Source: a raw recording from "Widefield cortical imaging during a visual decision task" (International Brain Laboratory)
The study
Head-fixed mice turn a wheel to report which side a visual grating is on, while calcium-dependent fluorescence is imaged live across the dorsal cortex. Grating contrast varies, including 0%; trials end in reward or error.

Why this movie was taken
It is one excerpt among many sessions and mice, collected to record cortex-wide activity during decisions; it was not chosen for its content and may be uneventful. Left panel: fluorescence under 470 nm light. Right panel: change from the excerpt's mean (mid-grey none, white +6%, black -6%), not corrected for blood flow, so changes may be partly vascular. One contrast is used for the whole movie. 417 frames cover 0 to 40.0 s (about 0.1 s apart). Scale, orientation and mouse line (hence the indicator) are not recorded. Trials (grating onset, side, contrast; outcome): 1.8 s right 12.5%, reward 2.3; 5.8 right 100%, reward 6.2; 9.4 right 0%, reward 9.8; 12.9 left 0%, error 13.3; 20.0 left 6.25%, reward 20.5; 23.6 left 25%, reward 23.9; 27.1 right 6.25%, error 27.6; 31.2 right 100%, error 32.5; 36.0 right 100%, reward 38.0.

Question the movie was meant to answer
Does fluorescence across the dorsal cortex change around gratings, responses, rewards or errors, and if so where and when?

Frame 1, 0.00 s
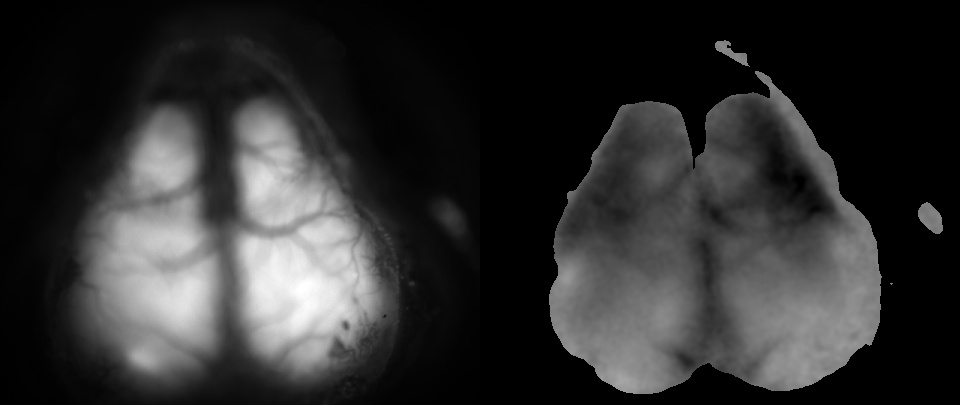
The dorsal cortex of an awake mouse is being imaged through the cleared or thinned skull: two hemispheres separated by the superior sagittal sinus, with branching veins draining toward it. Orientation is not recorded, but the narrow end is probably frontal and the broad end visual and retrosplenial, with motor and somatosensory areas between. When neurons fire, calcium enters and the indicator brightens, so each patch reports the summed activity of many cell bodies and neuropil. Active tissue also draws in blood about a second later, and haemoglobin absorbs both excitation and emitted light, so dimming can mean more blood as well as less firing. The task should recruit visual cortex at grating onset, then motor and somatosensory areas as the mouse turns the wheel, licks or moves its face.

Now, 1.8 s before the first listed grating, the cortex is not in a uniform baseline. Frontal and lateral territory sits below its excerpt mean, most deeply along one hemisphere's anterolateral flank, while posterior cortex is near its mean. Lower sensorimotor activity between movements could explain this, but the sinus and a tributary are also dark, so raised blood volume probably contributes. A single frame cannot separate the two.

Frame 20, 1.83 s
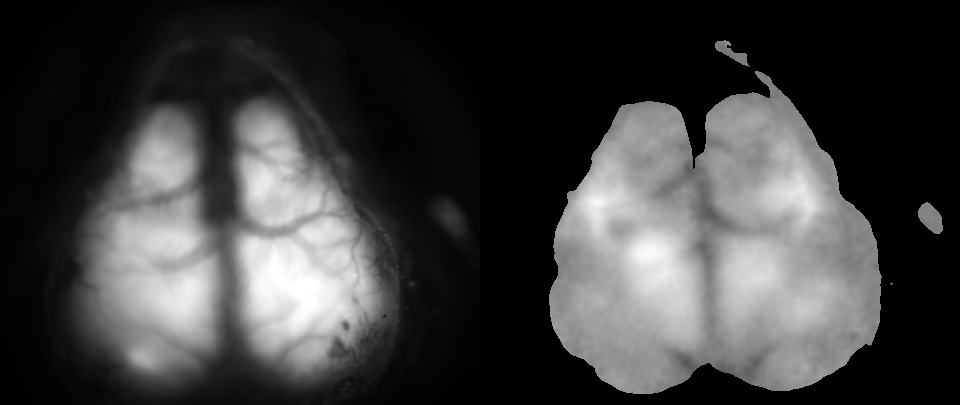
Sensorimotor cortex passes through a deep, bilateral trough and then rebounds. By 0.29 s frontal and lateral cortex of both hemispheres has dropped toward or past -6%, with medial frontal islands dimming less. It recovers from the front backward, leaving paired central patches that fade by about 1.25 s. A fall and recovery this fast suggests a coordinated lull in firing, with calcium being cleared, more than slow vascular change. The sinus loses its contrast while the patches persist, weakening the earlier suggestion that venous blood explains much of the dimming, though capillary blood could still contribute.

From about 1.25 s activity rises first in medial cortex behind the central veins, with anterolateral foci on both sides following within about 0.1 s; by 1.83 s the medial rise is the strongest, at 4.3%, and more so in one hemisphere. These are probably trunk or hindlimb and face or forelimb sensorimotor areas, engaged by anticipation, arousal or body and face movement. The rise began about 0.5 s before the 1.8 s grating, and in other mice visual cortex needs some 50 ms to respond (PMC8324299), so the grating did not start it. If this session followed the standard IBL task, the wheel had to be still for 0.4-0.7 s before the grating (PMC8137147), so wheel turning is not the likely source either.

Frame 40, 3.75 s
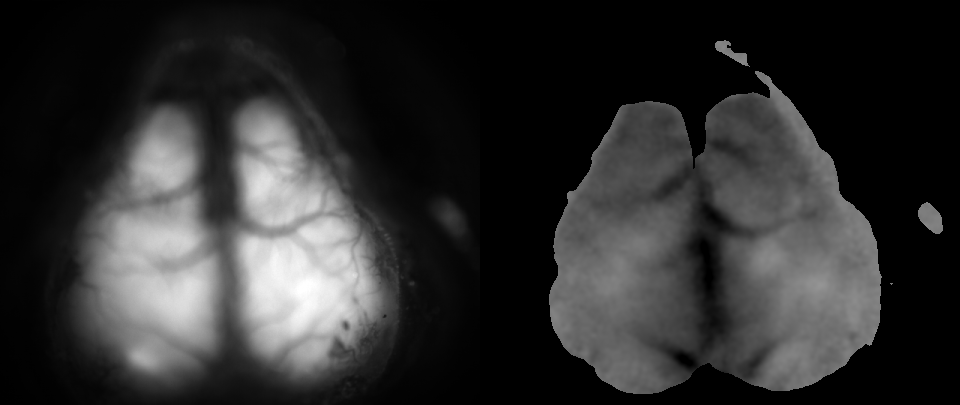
Sensorimotor cortex completes a movement-like burst, then settles through a smaller second rise into a dim state. By 2.12 s, medial patches in both hemispheres saturate alongside one hemisphere's anterolateral focus, while most cortex rises above its mean. This precedes the 2.3 s reward, so wheel turning or its preparation probably adds to the pre-grating rise; the posterior rise is equal in both hemispheres, so no visual response to the faint grating is separable. At 2.50 s the medial patches have faded, but the anterolateral focus persists. Licking or continuing limb movement could sustain it, as could slow calcium clearance.

The sinus and tributaries flare at 2.79-2.88 s and are neutral again within 0.1 s, too briefly for hyperaemia; a passing fall in venous blood volume, perhaps with straining or a change of posture, or brain motion along the imaging axis would fit better. Paired sensorimotor patches then return to about 2% at 3.17-3.37 s without any trial event, probably renewed limb or face movement. From about 3.5 s they fade, the sinus and tributaries darken strongly by 3.75 s, and medial and frontal cortex dims with them, so venous refilling, delayed hyperaemia and falling activity could each contribute.

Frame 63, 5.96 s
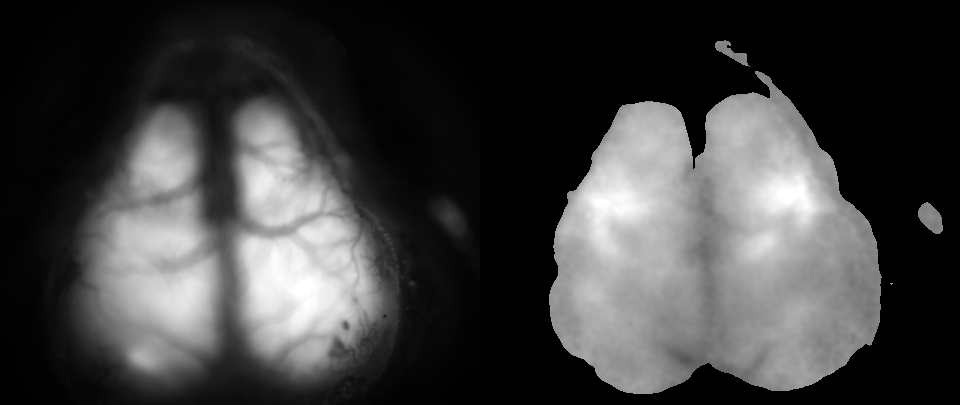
Sensorimotor cortex repeats the cycle seen around the first trial, a bilateral trough and then a burst. From 4.13 s anterolateral cortex dims in both hemispheres, reaching about -6% by 4.52 s, while medial frontal islands are relatively spared, as in the opening trough. Dimming extends into posteromedial cortex, probably retrosplenial, with a brief dip to about -6.5% at 4.90 s that is largely gone by 5.19 s. Such focal, quickly reversed dips, deepening as the sinus loses contrast, suggest a shared pause in firing more than venous filling, though local hyperaemia after the earlier burst could deepen them.

Anterolateral cortex and one medial patch are already rising at 5.58 s, before the 5.8 s grating and while the standard task would require a still wheel, so anticipation, arousal or facial movement probably starts this rise. By 5.96 s the anterolateral foci saturate bilaterally, before the 6.2 s reward, consistent with wheel turning or its preparation. About 0.16 s after the full-contrast onset, posterolateral cortex pulls ahead in one hemisphere, opposite the stronger anterolateral focus: 1.7% against 0.5%, after near-equal levels until then. This could be the start of a visual response in the hemisphere contralateral to the right grating, on top of the broad rise.

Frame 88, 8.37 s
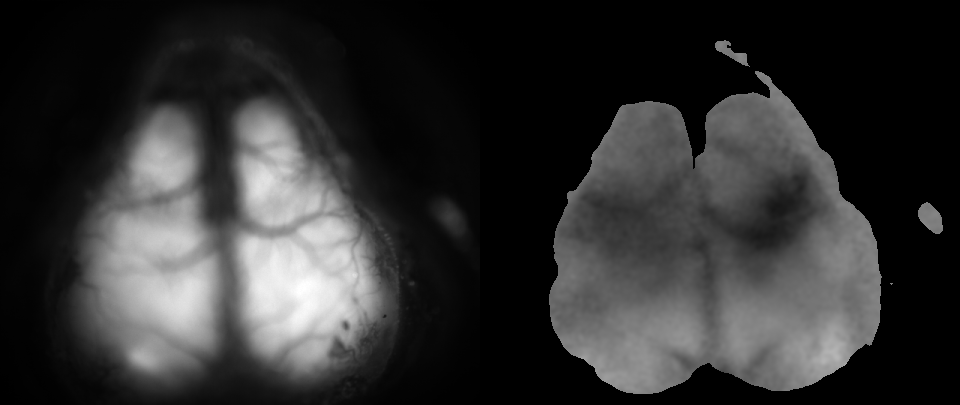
Visual cortex probably answers the full-contrast grating while sensorimotor cortex finishes its burst and swings into another trough. Posterolateral cortex brightens on both sides, but the hemisphere that led at 5.96 s reaches 3.8% against 1.9% by 6.15 s, before the 6.2 s reward, and 4.5% against 3.0% by 6.35 s. A contralateral visual response to the right grating explains the lead; the shared part may reflect movement or arousal. Around the reward, anterolateral foci stay active and saturate, longest in the other hemisphere, probably from wheel movement, licking or slow calcium clearance. Most of this activity fades by 7.12 s, leaving a small anterolateral focus until 7.60 s, perhaps continuing face or forelimb movement.

At 7.98 s the sinus and tributaries darken, probably from venous filling. By 8.37 s they lose contrast while anterolateral tissue darkens, deepest in the hemisphere whose focus had saturated longest. This trough is shallower than the last, about -3.5% on average over sensorimotor cortex. Local hyperaemia about 2 s after the burst would fit the overlap, and a fall in firing remains possible.

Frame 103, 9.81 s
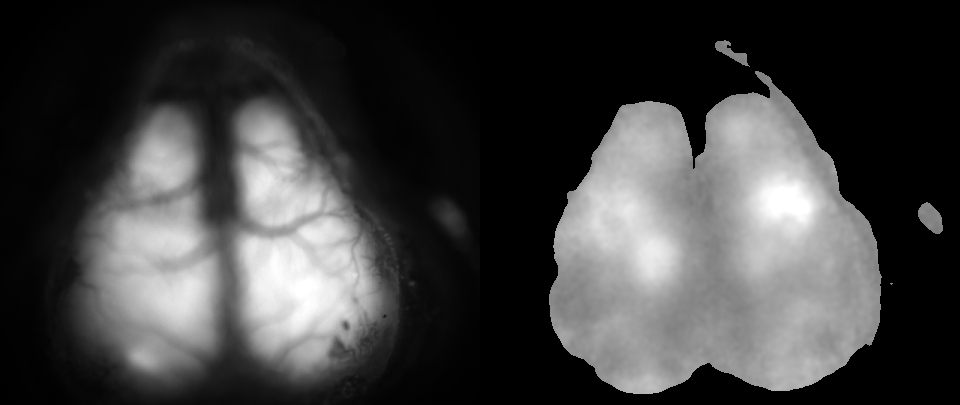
Sensorimotor cortex leaves the trough and fires a new burst on a trial with no visible grating. At 8.56 s the sinus and tributaries flare for only about 0.1-0.2 s while both dark sensorimotor areas keep their shape, so this venous change is separate from the trough; a brief pressure change or brain motion along the imaging axis could cause it. The trough is still bilateral at 8.65 s but nearly gone by 8.85 s, and the veins darken again only afterward, from 9.04 s. Local hyperaemia would usually clear over seconds, so this quick recovery weakens the vascular reading and makes a brief fall in firing more likely, though blood may add to it.

Paired medial patches, probably limb or trunk sensorimotor areas, emerge by 9.33 s with faint anterolateral foci, just before the 9.4 s trial onset. Anterolateral foci strengthen by 9.62 s, and one saturates at 9.81 s in the hemisphere where the trough was deepest; the medial patch is stronger in the opposite hemisphere. With 0% contrast, a grating cannot drive this burst, and it was well under way before the 9.8 s reward. Wheel turning, its preparation or arousal is the likelier source, supporting that reading of the earlier sensorimotor bursts. Posterior cortex shows little hemispheric difference, as expected without a grating.

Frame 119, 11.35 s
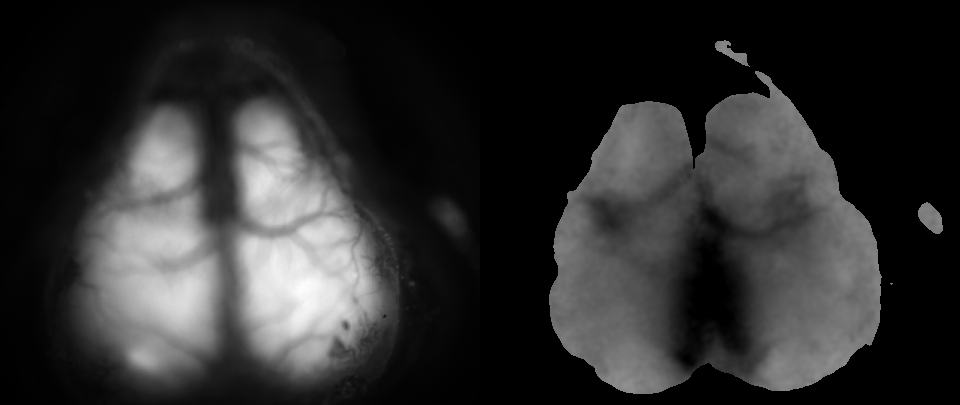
Sensorimotor cortex ends its burst after the 9.8 s reward, and a vascular swing then gives way to deep dimming along the posterior midline, probably in retrosplenial cortex. One anterolateral focus is still saturated at 10.10 s, perhaps from licking, continuing wheel movement or slow calcium clearance, but fades by 10.58 s.

The sinus and tributaries are bright by 10.10 s, near neutral at 10.87 s and dark from 11.06 s. Venous emptying and refilling, perhaps tied to licking, straining or posture, would fit; motion along the imaging axis could also change vessel contrast.

Tissue flanking the posterior sinus is only about 1% below its mean from 10.87 to 11.15 s, then falls to -5.7% by 11.35 s on both sides of the midline. Sensorimotor cortex is falling over the same 0.2-0.3 s, from near its mean to about -3%, and smaller dark patches appear near the former anterolateral foci. A fall this abrupt and shared across areas suggests reduced firing in retrosplenial and sensorimotor cortex together more than capillary filling, though the dark sinus means blood probably adds along the midline.

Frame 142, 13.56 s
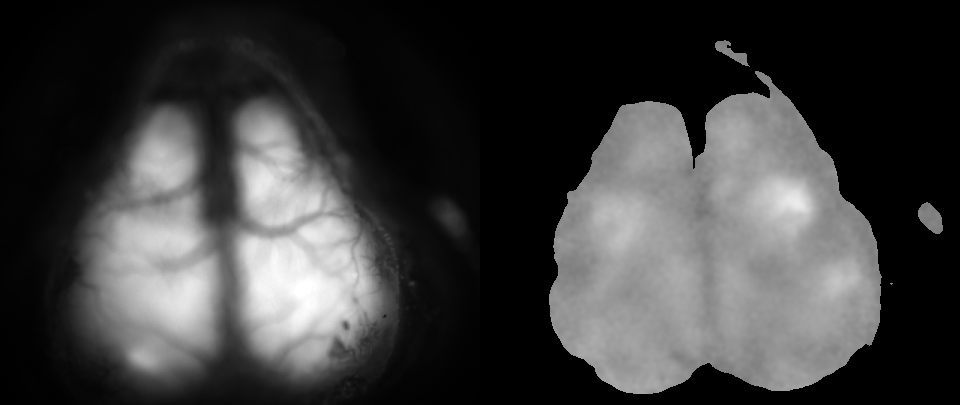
Sensorimotor and retrosplenial cortex go through a deep trough together, then a more modest burst surrounds the second no-contrast trial. Retrosplenial tissue bottoms first, near -9% at 11.54 s, and recovers to about -3.5% by 11.83 s, but dips again to about -6% at 12.02 s. Sensorimotor cortex falls more slowly, reaching about -5.7% at 11.73 s, as deep as the 4.5 s trough, and stays there to 12.02 s; oblique bands remain at 12.12 s and are mostly gone by 12.50 s. Because both areas began to fall together and the midline dips again during the sensorimotor trough, this looks like one widespread lull with faster, repeated dips in retrosplenial cortex, not suppression handed from one area to the other. Blood may deepen it, but 0.3 s dips are too fast for hyperaemia.

Faint medial and anterolateral activity has returned by 12.79 s, before the 12.9 s onset, again suggesting anticipation, arousal or facial movement. By 13.17 s anterolateral foci are active bilaterally, joined by a posterolateral focus in one hemisphere, perhaps whisker cortex. All of this precedes the 13.3 s error. By 13.56 s medial activity has faded and one anterolateral focus persists, so no distinct error response is visible yet.

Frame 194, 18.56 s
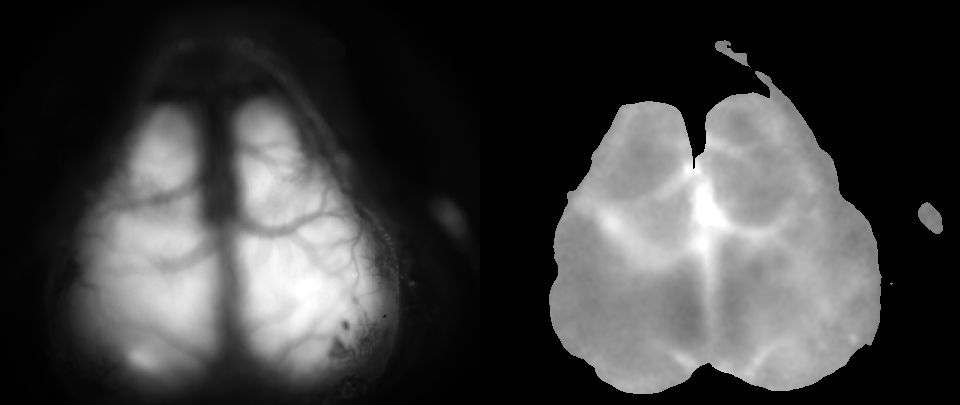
Posterior cortex produces the strongest activation it has shown so far, after the 13.3 s error. It builds from about 14.0 s, and by 14.42 s probable visual and retrosplenial areas saturate, far more strongly in the hemisphere whose anterolateral focus persisted, while frontal cortex dims. No grating was visible on this trial, so arousal, posture change or error feedback are candidate causes; one trial cannot show that the error caused it. The sinus brightens too, so reduced venous blood or brain motion may contribute, but the posterior patch extends well beyond the veins and is one-sided.

The activation is gone by 15.0 s, when retrosplenial tissue briefly dips below its mean. Sensorimotor cortex enters a bilateral trough, present at 15.19 s, focal at 16.06 s, deepest near 16.5 s and nearly gone by 17.69 s. It outlasts earlier troughs, fitting sustained low firing during stillness, with local hyperaemia possible. A small posterior dark patch at 16.06 s, where activity had saturated, could be delayed hyperaemia.

The sinus stays brighter than neighbouring medial frontal tissue from about 14 s to 18.56 s, flickering within tenths of a second, so this long pause without a trial has a lasting venous change that needs no reward. A broader anterolateral band in one hemisphere by 18.56 s may include renewed activity.

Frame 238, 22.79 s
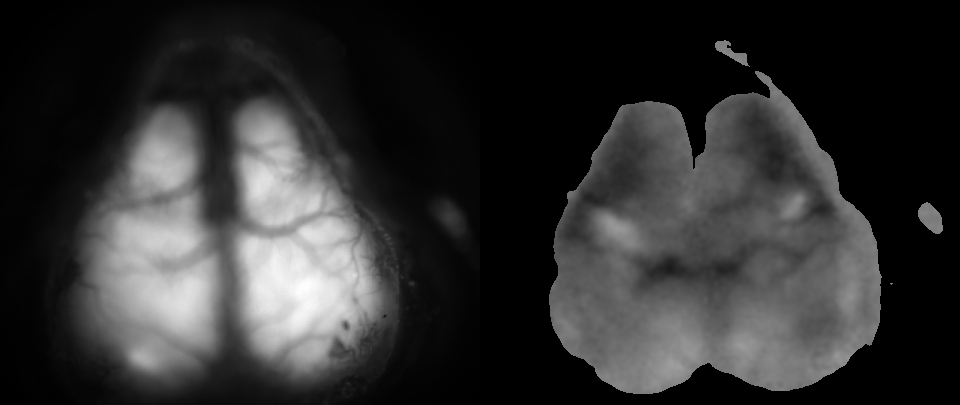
Sensorimotor cortex produces its largest burst so far, in two waves, and again starts before the grating. Paired medial patches, probably limb or trunk areas, rise by 19.23 s while the anterolateral band seen at 18.56 s fades, so that band was transient at most. By 20.00 s, grating onset, bilateral anterolateral foci are at or near saturation with one medial patch, too early for a visual response and more consistent with anticipation, arousal or facial movement.

The first wave climbs to about 6.5% by 20.19 s and peaks near 7% at 20.48 s, as the mouse completes its choice, with medial and frontal cortex widely saturated around the 20.5 s reward. Most of it therefore precedes reward and fits wheel turning. The sinus brightens too, so reduced venous blood or brain motion along the imaging axis probably inflates the signal.

Activity falls to about 1% by 21.35 s, leaving paired medial patches, and then a second wave lifts these patches and the neighbouring anterolateral cortex to about 5.6% near 21.8 s, well after reward. Renewed limb movement or licking could drive it.

By 22.79 s frontolateral cortex dims bilaterally, leaving small anterolateral foci. A narrow dark band crosses the midline behind the former patches, partly along a draining vein; venous filling, delayed hyperaemia or reduced firing could each contribute.

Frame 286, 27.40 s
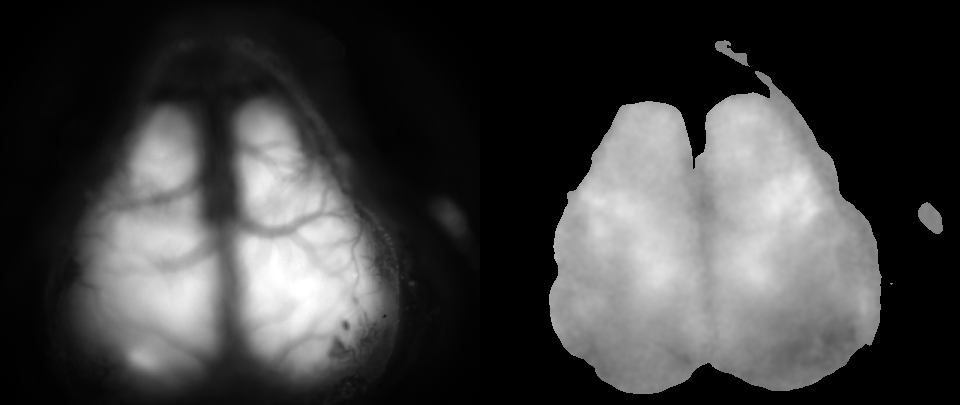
Sensorimotor cortex runs through two complete trough-to-burst cycles, one per trial. The dark band at 22.79 s was the leading edge of a trough in which retrosplenial tissue dips sharply near 23.1 s, and which by 23.56 s passes -6% in much of both hemispheres and along the posterior midline. In the standard IBL task the wheel must be still for 0.4-0.7 s before a grating (PMC8137147), so this pre-trial trough may reflect held stillness.

Here the 23.6 s grating meets no visible pre-grating burst, so the earlier pattern is not universal. The rise starts afterward: sensorimotor cortex lifts from -5.3% at 23.65 s to 0.8% at 23.94 s, starting before the 23.9 s reward, with the midline changing fastest. Response to the grating, wheel movement or arousal could drive it; reward cannot have started it. By 24.33 s medial and one hemisphere's anterolateral cortex are active beside a brighter sinus. At 25.10 s the opposite anterolateral focus saturates beside medial patches while the veins are dark, favouring real activity, perhaps licking or limb movement.

A second trough bottoms near 26.35 s, again with a sharp retrosplenial dip; a posterolateral patch active at 25.10 s is dark by 26.63 s, possibly delayed hyperaemia. Recovery begins about 0.4 s before the 27.1 s grating and is near the mean by its onset, and by 27.40 s most cortex is above its mean, before the 27.6 s error. The faint grating therefore did not start this rebound, though it may have added to it.

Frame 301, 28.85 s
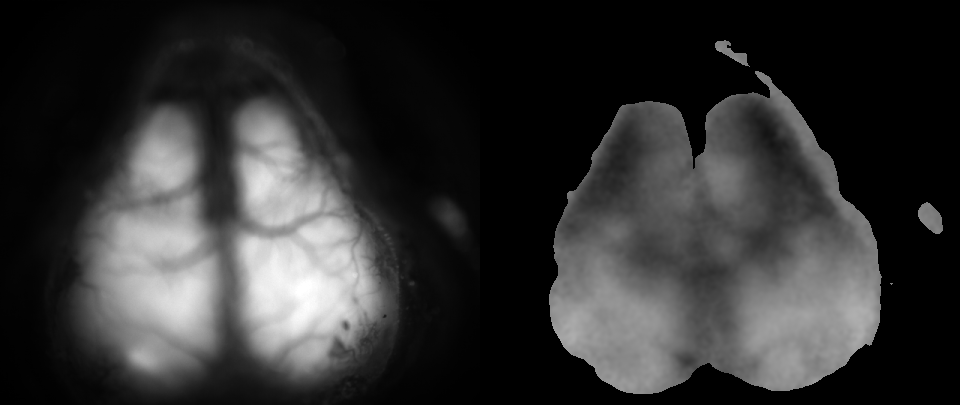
Sensorimotor cortex completes its burst around the 27.6 s error, then falls into a trough that starts frontally. At 27.69 s medial cortex, probably limb or trunk areas, saturates, more strongly in one hemisphere. It was already rising at 27.40 s, so wheel movement explains it better than error feedback. Paired patches outlast the vein brightening and become more symmetric by 28.08 s, supporting real bilateral activity, perhaps continued limb movement.

The veins brighten at 27.69 s, are neutral by 27.88 s, flare again at 28.37 s and turn dark 0.1 s later. Such quick reversals are too fast for hyperaemia. The vessels do not shift sideways enough to matter, so brief venous pressure changes or brain motion along the imaging axis are likelier.

Frontolateral cortex dims from 28.37 s, and by 28.85 s the dimming reaches the former patches and the posterior midline. Because it begins outside the most active tissue, falling firing probably leads, with hyperaemia possibly adding medially. Posterior cortex stays only slightly above its mean, so the strong activation after the first error is not repeated, weakening its link to error.

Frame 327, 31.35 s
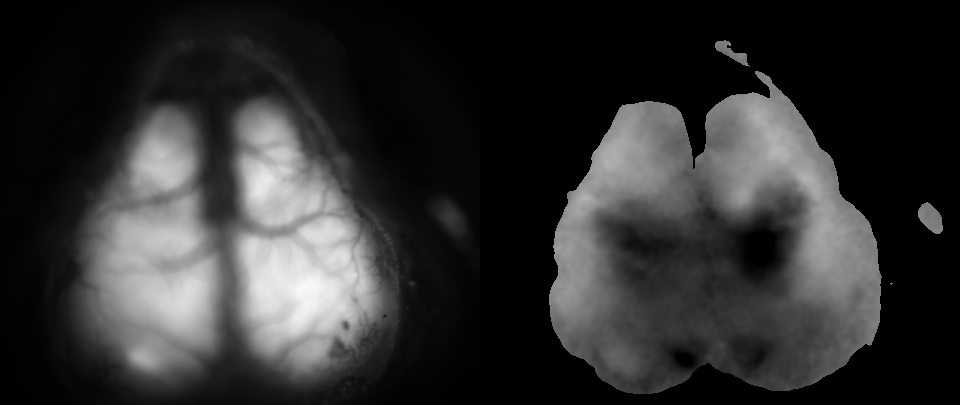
Sensorimotor cortex enters the deepest and longest bilateral trough so far, then recovers unevenly. Within 0.4 s paired areas, probably limb sensorimotor cortex, pass -6%. They stay there through 30.48 s, while the sinus is mostly not outlined, arguing against venous filling. The abrupt onset suggests falling firing, as during held stillness, but local hyperaemia 1-3 s after the 27.69 s burst could deepen and prolong it.

Retrosplenial cortex does not share this sustained trough but dips repeatedly within it, near 29.0, 29.5, 30.6 and 31.1 s, mostly recovering within a few tenths of a second. Such dips are too fast for hyperaemia alone and suggest brief pauses in firing.

Both errors have now been followed by a long trough. The standard IBL task lengthens the interval to 2 s after errors (PMC8137147), but here the next grating came only 3.6 s after the error, barely later than the 3.1-3.5 s after rewards, so extra waiting cannot explain this one.

One medial frontal focus, perhaps secondary motor cortex, brightens by 30.10 s directly in front of the trough and persists, so the suppression is not global. By 31.35 s frontolateral cortex has risen, a trend already under way at 30.96 s, before the 31.2 s grating. One hemisphere's core stays below -6%, and posterolateral cortex gives no clear visual response 0.15 s after onset.

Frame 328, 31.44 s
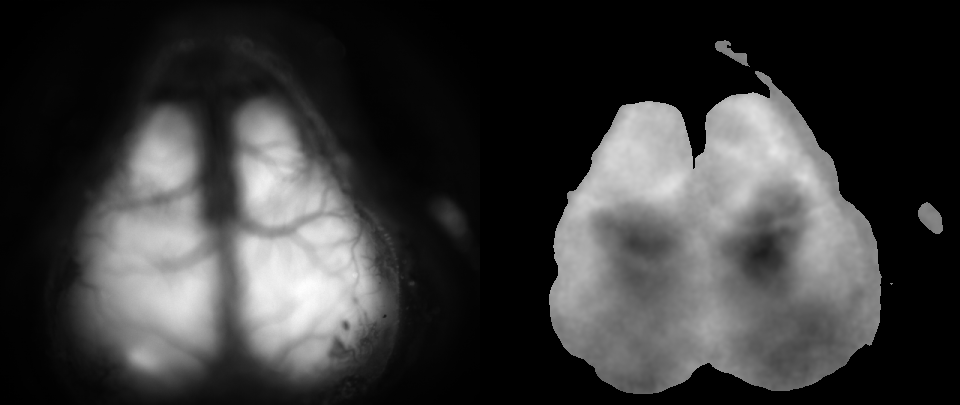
The whole dorsal cortex lifts together in about 0.1 s, and within that lift posterolateral cortex begins to favour one hemisphere, so a visual response is probably starting. Most sensorimotor and frontal areas gain 2-3%; the deeper trough core rises above -6%, while both paired dark areas keep their shape. Medial frontal activity, previously clearest in one hemisphere, now appears in both, probably secondary motor cortex engaging as movement or arousal begins.

A broad rise in excitation could produce this shared step, but the sinus territory gains most, about 5%, so reduced blood absorption or brain motion along the imaging axis may add an offset. The small dark patches beside the posterior midline vanish too fast for hyperaemia to clear, making a calcium change or motion likelier.

A shared offset does not explain the hemispheric difference. About 0.24 s after the full-contrast grating, posterolateral cortex gains 1.9% in the hemisphere that led after the 5.8 s full-contrast grating and only 0.4% in the other, though it is only just back at its mean and forms no bright focus. The side fits the right grating driving contralateral visual cortex. The outcome is still a second away, so it plays no part.

